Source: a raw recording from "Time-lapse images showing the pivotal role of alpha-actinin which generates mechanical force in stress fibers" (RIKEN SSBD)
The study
The authors use mouse C2C12 myoblasts expressing either an shRNA against all four isoforms of the actin crosslinker alpha-actinin (a knockdown) or a non-targeting shRNA. The collection holds confocal time-lapses of myosin IIA and actin in stress fibers, FRAP of GFP-actin on a stress fiber, and 4-hour phase-contrast migration movies on fibronectin-coated glass or soft gel.

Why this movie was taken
It is one of several recordings in a single-cell migration assay comparing control and knockdown cells on the two substrates. This one shows non-targeting control cells, seeded sparsely on a 2.3 kPa fibronectin-coated polyacrylamide gel and grown overnight. Single panel; grey is phase contrast (Nikon BioStation IM, 37 °C, 5% CO2), with no fluorescence, so stress fibers and alpha-actinin are not labelled. There are 25 frames, 10 min apart, 0 to 240 min; 0.441 µm per pixel, field 353 x 265 µm. No stimulus or drug is recorded. Seven focal planes 2 µm apart were taken; the sharpest overall is shown throughout. Contrast is fixed, so bright halos can clip; drift and background are uncorrected. A whole-field brightness change is probably instrumental, and stationary blurred rings are probably optical or out-of-focus material (both inferred).

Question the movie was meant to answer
How do control cells change shape and position on a soft substrate over 4 hours, as a reference for the knockdown cells?

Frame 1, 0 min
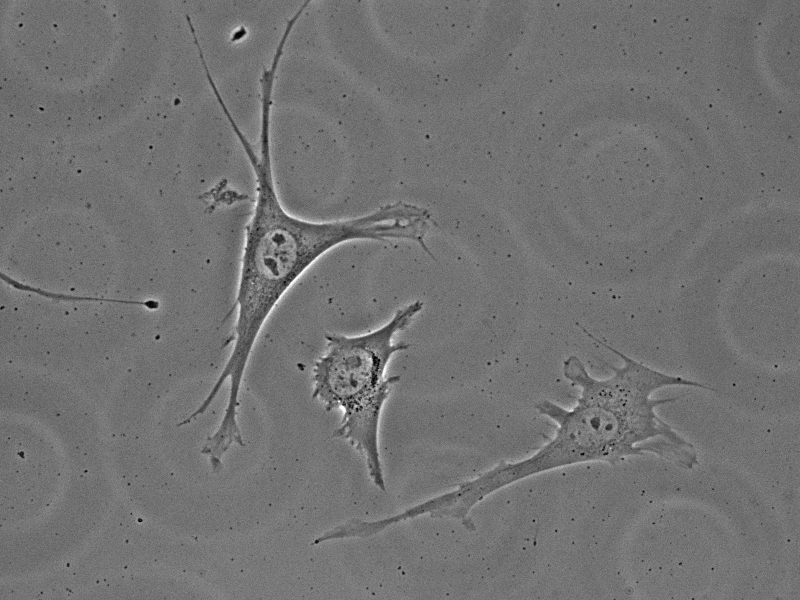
Three mouse myoblasts, plus a process reaching in from a fourth, are spread on a soft gel, probably held in shape by a balance between adhesion and contraction. In cells like these, integrins grip fibronectin and actin polymerisation pushes the edge out. Myosin II pulls on actin bundles crosslinked by alpha-actinin, and migration requires front protrusion to be coupled to rear release. A 2.3 kPa gel yields under that pull, so adhesions and stress fibers usually mature less than on glass. These control cells keep their alpha-actinin, and the movie sets the baseline for how they move and reshape.

All three are in interphase, with intact nuclei and dark nucleoli, and are well attached after the overnight culture. The largest is multipolar: smooth concave edges run between its long arms, as expected of a cortex under tension between anchored tips. One arm ends in a fan that is probably a protrusive front, while the thicker of its two upper arms leaves the field, so that anchor cannot be seen. The compact central cell has short spikes around its margin and dark granules, probably vesicles or lipid droplets, packed beside its nucleus. The third is polarised, with a broad, lobed end holding the nucleus and a long tapering tail, which suggests a front and rear. A single frame cannot show which ends are advancing.

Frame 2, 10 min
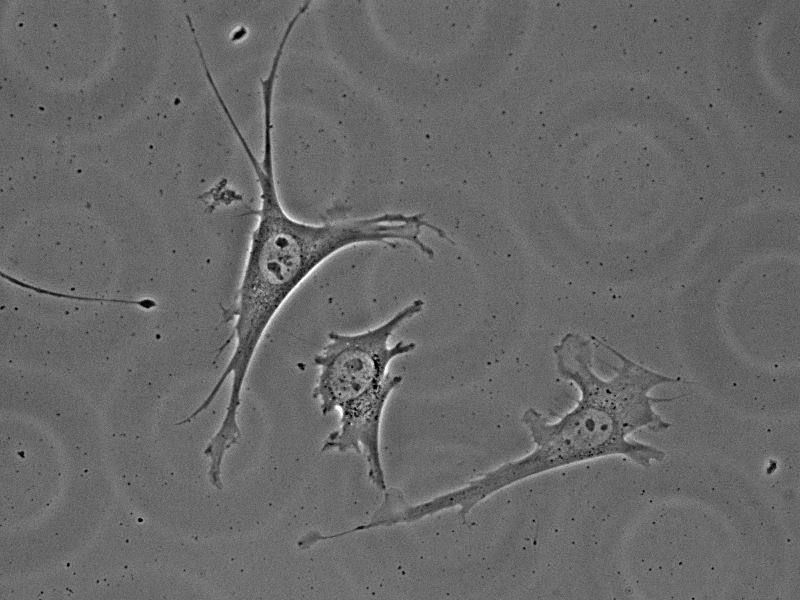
The cells are rebuilding their edges much faster than they move their bodies. The biggest change is in the polarised cell, and it weakens my earlier front-rear reading. Its "tail" now puts out a thin new sheet along its side, next to the compact cell's lower tip, and its end has advanced about 6 µm as a small fan. Meanwhile the far side of its broad end has pulled in by roughly 15 µm, although other lobes there have widened. Its nucleus has shifted a few micrometres toward the tail, so both ends compete and polarity is not settled.

In the multipolar cell, the fan has lost its thin sheet, leaving dark ribs and slender processes, some reaching further out. Probably actin-driven protrusion stalled between persistent, still-anchored bundles. Its lower arm has narrowed and lengthened by nearly 10 µm, while the smooth concave edges persist, consistent with continued tension. The compact cell mainly remodels its marginal spikes around a body that stays in place.

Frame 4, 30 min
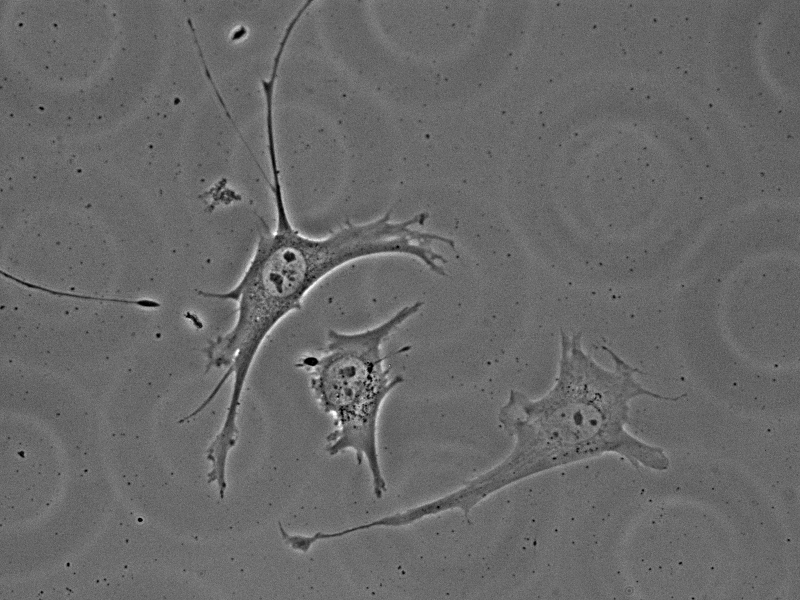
The multipolar cell is now coupling protrusion to retraction: its body is withdrawing from the two upper arms while new edge forms elsewhere. The broad base of those arms empties by roughly 20 µm, mostly by 20 min, and one arm thins to a thread although its far part stays in place. Probably contraction pulls cytoplasm inward while old adhesions hold. The nucleus moves about 6 µm away from these arms. The side arm's thin membrane returns along its upper margin, and spikes and a small ruffled sheet form on the opposite flank.

The polarised cell's side sheet, seen at 10 min, was gone by 20 min, so it was a transient probe. Yet its nucleus has shifted another 6 µm, about 4 µm of it toward the tail, a neighbouring lobe has advanced, and edge on the far side has drawn back between anchored spikes. This gives modest support to reversal, though a blunt far lobe persists.

The compact cell draws one spike into a thread and barely moves. A stationary speck beside it is replaced by a dark body on its margin, so the cell has probably gripped loose material and begun to haul it in.

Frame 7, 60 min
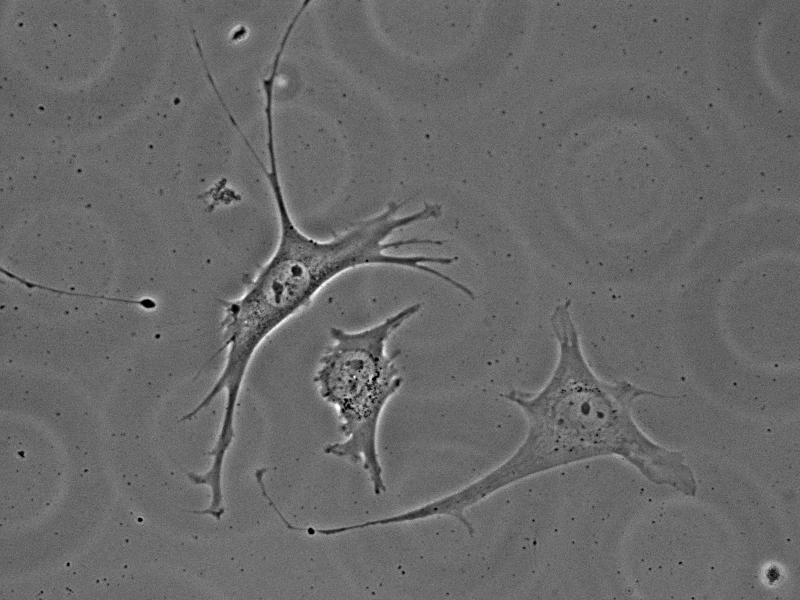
The polarised cell is now re-advancing its original broad end and shrinking its tail, so my 30 min case for reversal looks wrong. The far lobe spreads about 17 µm into a wide sheet and the upper lobe lengthens by about 13 µm, while the nucleus moves roughly 5 µm back from the tail. The tail's fan collapses toward a bead from 40 min, yet a thin process there advances by more than 20 µm, so that end still probes. Probably the broad lobes are winning most of the protrusive actin, under shared cortical tension.

The multipolar cell shows how short-lived an advance can be here: its flank sheet expands through 50 min, then withdraws about 20 µm within 10 min, leaving fine threads, probably retraction fibres on surviving adhesions. Sudden adhesion failure or a local burst of contraction could explain that speed. The side-arm fan splits into long spikes, and the nucleus moves about 5 µm further from the upper arms, which keep their hold. The compact cell reabsorbs its drawn-out spike, and the dark body on its margin is gone by 50 min, but the cell stays put.

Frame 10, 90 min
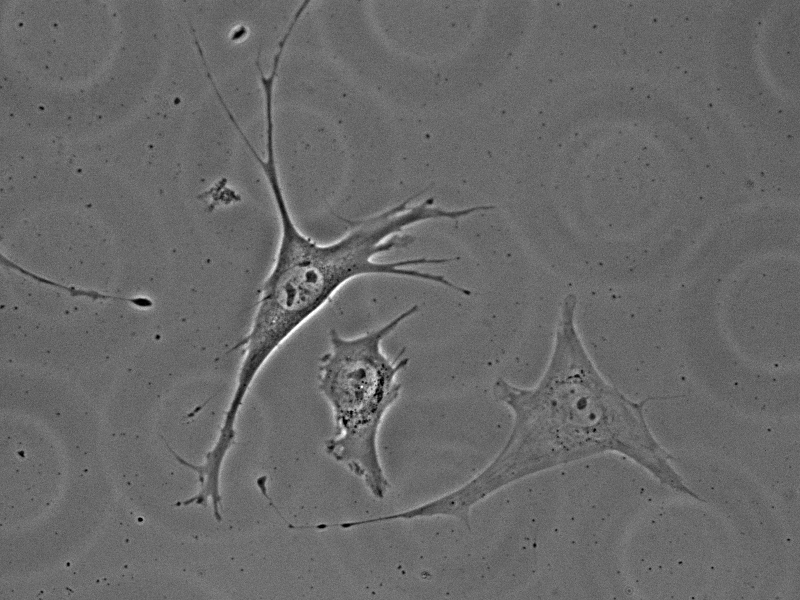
The multipolar cell is pulling in its old flank and investing in its side arm, the clearest sign of directed movement so far. The nucleus shifts another 6 µm or so, mainly toward the side arm, as that arm's top prong lengthens by about 24 µm. The flank tightens into a smooth edge with only a few spikes. A branch of the lower arm, still joined at 80 min, thins out by 90 min and leaves a dark remnant on the gel, so its adhesion probably outlasted the link to the body. A new sheet facing the compact cell lasts only from about 70 to 80 min.

The far sheet of the polarised cell narrows to an anchored taper, so my 60 min view that the broad lobes were winning overstated a transient spread. Its body instead fills in between the upper lobe and the far side, and the tail thins and beads, probably as cytoplasm drains inward. The compact cell fills in between its lower prongs, and its nucleus shifts only about 4 µm.

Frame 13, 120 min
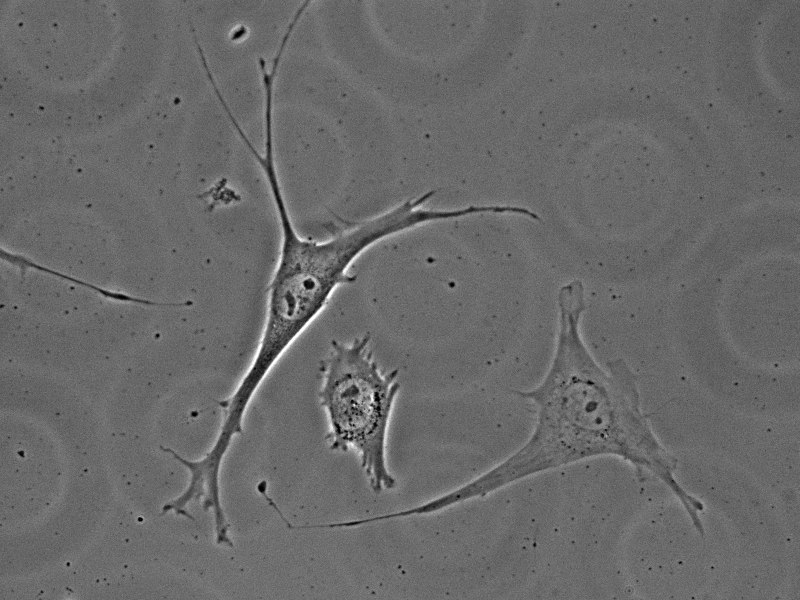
All three cells now couple release on one side to a body shift, with anchor points apparently outlasting the membrane they held. The multipolar cell collapses its side arm's lower prongs: by 100 min their base has withdrawn and left taut threads, and by 110 min only dark remnants of the tips and short strands stay on the gel. The surviving top prong extends about 20 µm and the lower arm's branched end about 11 µm. The nucleus moves some 4 µm toward the lower arm, so the directed movement toward the side arm I favoured at 90 min looks more like stretching between opposed ends.

The compact cell finally moves, about 8–9 µm toward its lower tip, as its upper process is reabsorbed; contraction probably pulls it toward the anchored tip.

The polarised cell loses its lobe facing the compact cell and spreads thin membrane on the opposite side by 110 min. Its nucleus shifts 4–5 µm the same way while the bend in the tail holds, restoring a tentative front. The fourth cell's process also extends nearly 20 µm.

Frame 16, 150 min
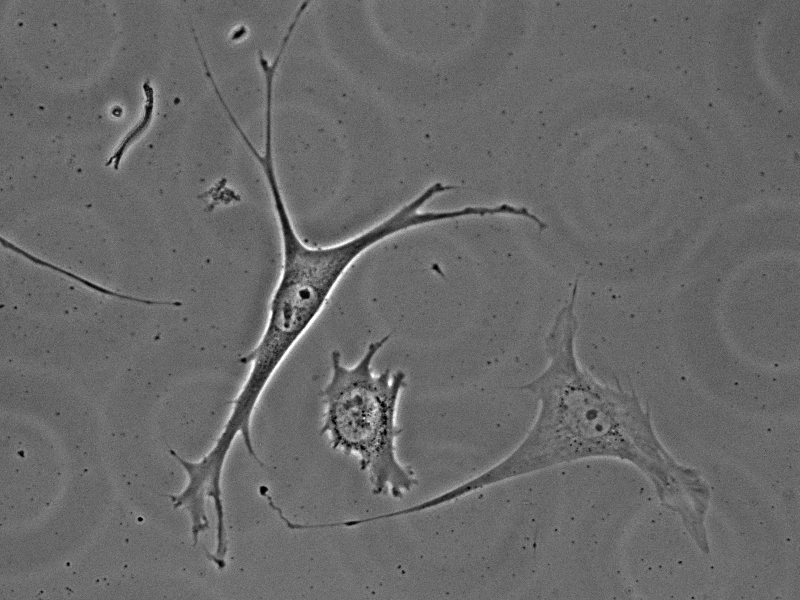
The polarised cell again builds a broad advance and loses it, then shifts protrusion to its far arm. The thin flank membrane spreads into a wide ruffled sheet by 130–140 min but is withdrawn by 150 min, while the far arm, thinned to a thread at 130 min, fills into a fan. Its upper lobe thins to a spike, then partly refills, so surviving processes probably guide renewed actin-driven spreading. The nucleus shifts only about 3 µm and the tail tip holds, leaving the front tentative.

The compact cell continues its slow move: its lower tip flares into a fan and its nucleus follows by 5–6 µm, as upper spikes stay anchored and lengthen. The multipolar cell's nucleus moves another 5 µm toward its lower arm, whose tip advances about 9 µm, giving that direction more support. A ruffle beside the nucleus lasts only at 130 min.

The multipolar cell also takes back material it had left behind. At 130 min a short process from its lower arm reaches the remnant of the old branch, and by 140 min the remnant is gone, presumably drawn into the cell. The two remnants of the side prongs, linked by a visible strand, draw together across about 14 µm; elastic recoil or leftover contractility could pull them.

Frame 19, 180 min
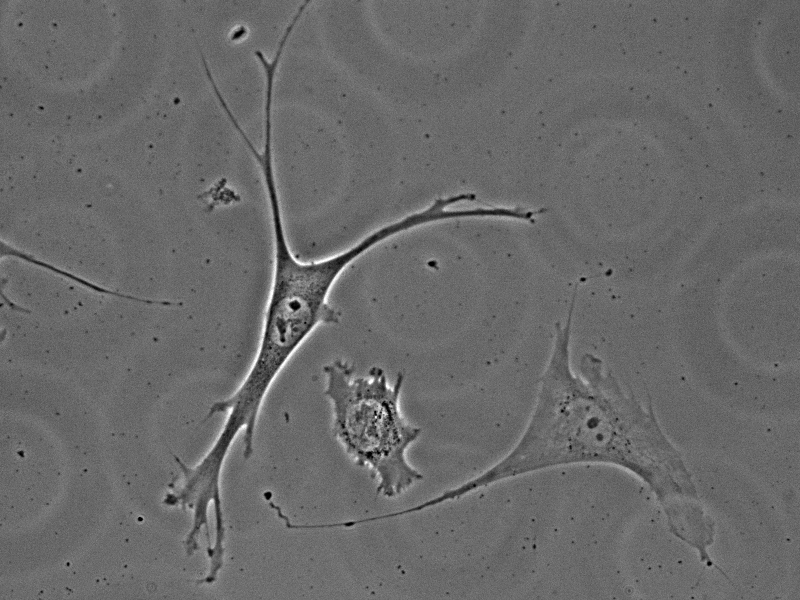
The multipolar cell is being hauled toward its lower arm, now the best-supported direction of travel. Its nucleus shifts another 6–7 µm that way and the lower arm's tip advances about 8 µm by 170 min. The side arm stays anchored, but the thinner upper arm's tip slides back by more than 10 µm by 170 min, so part of the rear is beginning to give. The side arm's fork moves outward about 12 µm as its base narrows, probably because contraction draws cytoplasm inward. A ruffle appears beside the nucleus at 180 min; earlier ones there were brief.

The polarised cell's far arm extends about 11 µm by 160 min, narrows to a stalk with a bulbous tip at 170 min, then pulls back a similar distance and leaves a thread. The upper lobe also thins to a thread. The margin facing the tail tightens into one smooth arc, consistent with tension between anchored ends, while a new flank sheet forms.

The compact cell loses its long upper spike by 160 min, so that anchor was temporary. Its nucleus moves about 6 µm, but its lower tip holds as a flank lobe forms. From 170 min its nucleoli are harder to pick out.

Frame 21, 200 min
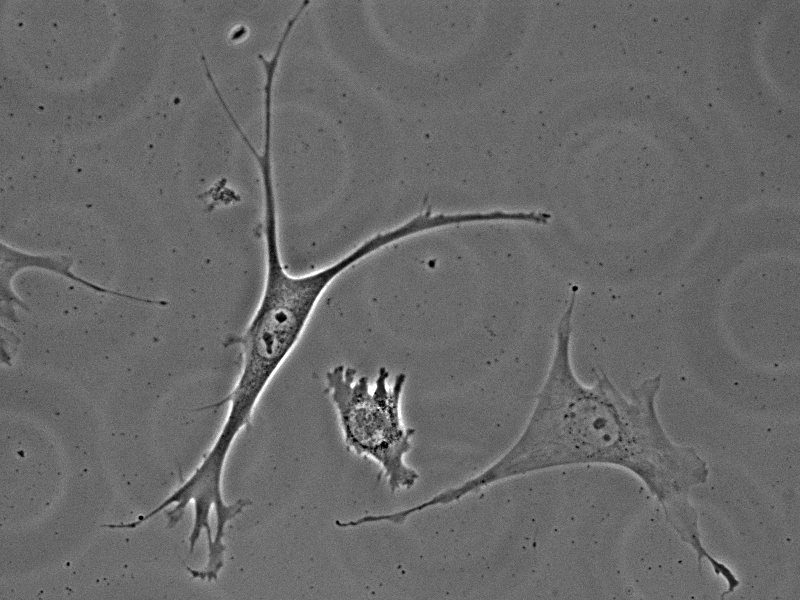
The polarised cell finally releases its tail, so its tentative front-rear axis now looks more convincing. The tail end, anchored for over an hour, loses its kinked tip by 190 min and then shortens by about 24 µm in 10 min. That jump suggests stored tension was released when adhesions failed. Meanwhile the far arm advances about 15 µm and a ruffled sheet widens on the flank away from the tail, although the nucleus moves only about 3 µm that way. The upper lobe refills as its thread's remnant is drawn in.

The multipolar cell keeps travelling toward its lower arm: its nucleus shifts another 8 µm, and one branch there extends about 30 µm, thinning as it goes. The side arm's fork merges into one process whose tip stays anchored. The ruffle at 180 min was again brief, and a small one now forms on the opposite side. The fourth cell brings broad lamellae into view behind its process.

The compact cell's nucleus stops moving and its spread area falls by roughly a quarter. Its upper margin retracts between fixed spikes and its lower fan narrows, probably because contraction outweighs protrusion. Its nucleoli no longer stand out in a granular nucleus, which could mark mitotic entry or simply a thickening body.

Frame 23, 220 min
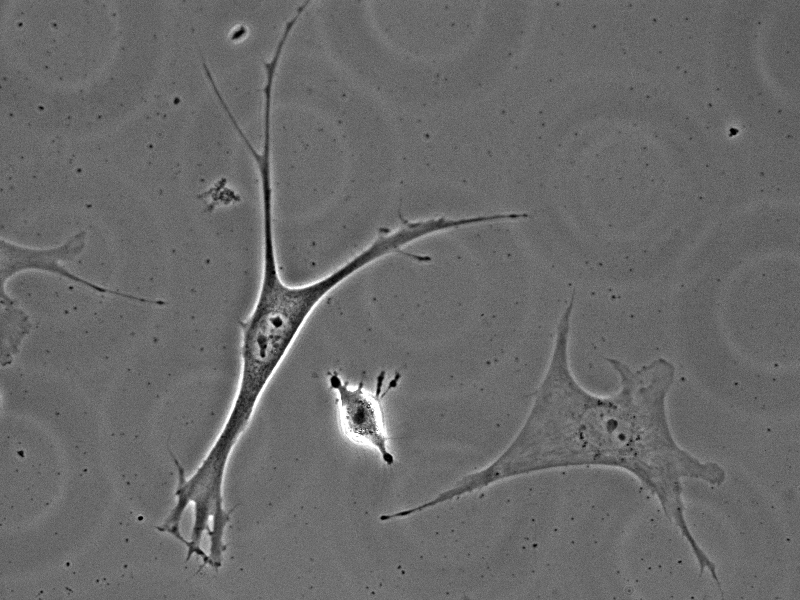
The compact cell is rounding up, so the contraction I noted at 200 min now involves the whole cell. Its margin smooths by 210 min, then the body narrows from about 23 to about 15 µm across and gains a strong phase halo as it thickens. Its tips stay tethered, with dark beads on two of them. A dense central mass replaces the visible nucleus. Mitotic entry would fit, especially as the nucleoli had already faded, but without a DNA marker, simple detachment or early death remains possible.

The polarised cell strengthens its front-rear axis: its tail draws in another 20 µm, its nucleus moves roughly 5 µm away from it, and a flank process fills into a lobe. Its far arm, however, pulls back by about 8 µm.

The multipolar cell's advance stalls. Its newly extended lower branch collapses, mostly after 210 min, and its nucleus moves only about 3 µm. The side arm's tip finally slips about 10 µm, while a new thread reaches the dark remnant of the old prongs at 210 min and ends in it by 220 min, so the cell is probably reclaiming what it left behind.

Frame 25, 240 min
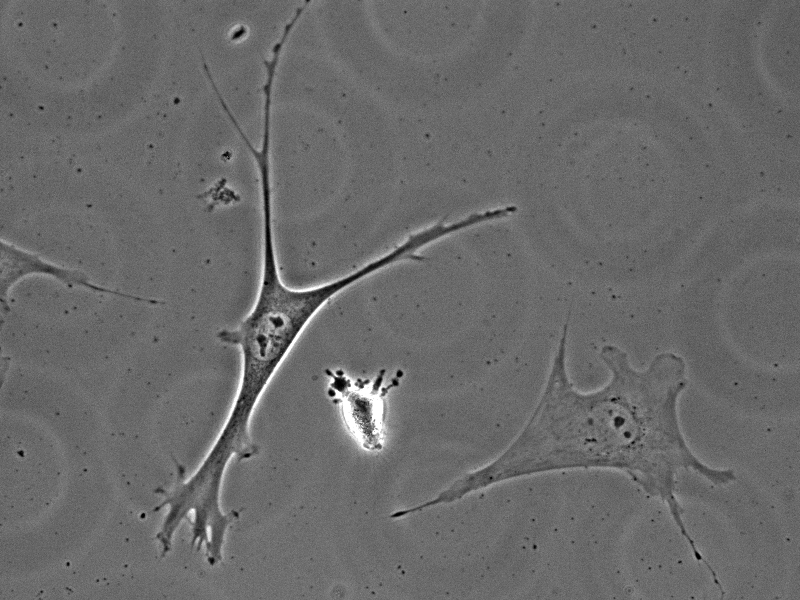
The compact cell keeps losing its grip, but not as a clean mitotic rounding. By 230 min its lower tip has pulled in about 9 µm, leaving faint fibres. By 240 min the body is a bright, granular wedge, with dark beads multiplying on the still-tethered upper tips and small bulges at the lower end. No chromosome plate or furrow is visible. In a sibling control recording on the same gel, a dividing cell kept a smooth oval outline over three frames (80–100 min) and had split by 110 min. This cell instead becomes narrow and irregular, so I now favour detachment or early death, though mitosis remains possible.

The polarised cell continues forward slowly: its tail draws in another 4–5 µm, its nucleus shifts about 3 µm away, and rounded flank lobes spread. The far arm thins to a beaded thread, probably as cytoplasm drains inward.

The multipolar cell's nucleus stays put as the side arm slips about 6 µm, and the process that met the old remnant shrinks to a short spur. Membrane fills roughly 12 µm between the lower prongs after their cross-strand is lost, and a short protrusion emerges beside the nucleus. In these last 20 min the control cells remodel their edges much more than they travel.

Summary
Integrin adhesion, actin protrusion and myosin contraction are known to drive migration in cells like these; here only their outcome, shape and position, is visible. The myoblasts repeatedly built and lost edge while a few anchored tips set their shape. The multipolar cell withdrew from its upper arms (by 30 min), briefly favoured its side arm (90 min), then travelled toward its lower arm (120–200 min) and stalled. Its thinner upper arm began to slip at 140–170 min, and its nucleus ended about 36 µm from its start. The polarised cell switched its apparent front several times, then released its tail in a jump between 190 and 200 min. Its nucleus wandered up to 10 µm away and back, ending only about 10 µm from its start. The compact cell stayed within about 6 µm for 90 min, crept about 17 µm toward its lower tip by 200 min, then rounded and lost spread area.

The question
The movie answers this partly. Control cells on soft gel continually change shape: the 0, 60, 120, 200 and 240 min frames show fans becoming spikes, lobes appearing and vanishing, and smooth concave margins persisting between anchored tips. Two sibling control recordings show similar shifting fans and long tails. Displacement is uneven. Net displacement of the multipolar nucleus averaged roughly 9 µm/h and that of the polarised one 2–3 µm/h, while the compact cell moved mainly between 90 and 200 min. Edges therefore outpace bodies least clearly in the multipolar cell. Field drift was only about 0.3 µm over the 4 hours, so these displacements are real. Three cells, one of which rounded, are still a weak reference. Neither knockdown nor glass is shown, so no role for alpha-actinin or stiffness can be inferred.

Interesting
1. The compact cell rounds between 200 and 240 min into a granular wedge with beaded tethers, after its nucleoli fade from about 170 min. Fading nucleoli and tethers fit mitosis, in which adhesions disassemble and retraction fibres form (PMC9106588). Yet a dividing sibling control cell stayed smooth and oval over three frames before splitting, whereas this one becomes narrow and irregular. I lean weakly toward death or detachment. A DNA label with annexin V or a caspase reporter, filmed longer, would distinguish them.

2. Dark remnants outlast the arms that made them, and the cell takes some back. The lower arm reaches one remnant at 130 min and it is gone by 140 min. Two from the side prongs draw together across about 14 µm along a visible strand, and a new process contacts the merged remnant at 210 min. I am fairly sure of the remnants and contacts; the uptake and the force pulling the pair together are inferred. They might be retraction-fibre tips or migrasome-like bodies, which are held to matrix by integrins in other cells (PMC5674152). Membrane, tetraspanin and integrin markers, with gel beads to measure force, would test this.

3. Broad sheets are short-lived: several vanish within 10–20 min (10–20, 50–60 and 140–150 min), while thin processes persist. Weak adhesion maturation on soft gel could explain this, with low confidence; C2C12 traction does rise with gel rigidity (PMC12120709). Faster imaging of paxillin and actin on gels of different stiffness would test it.

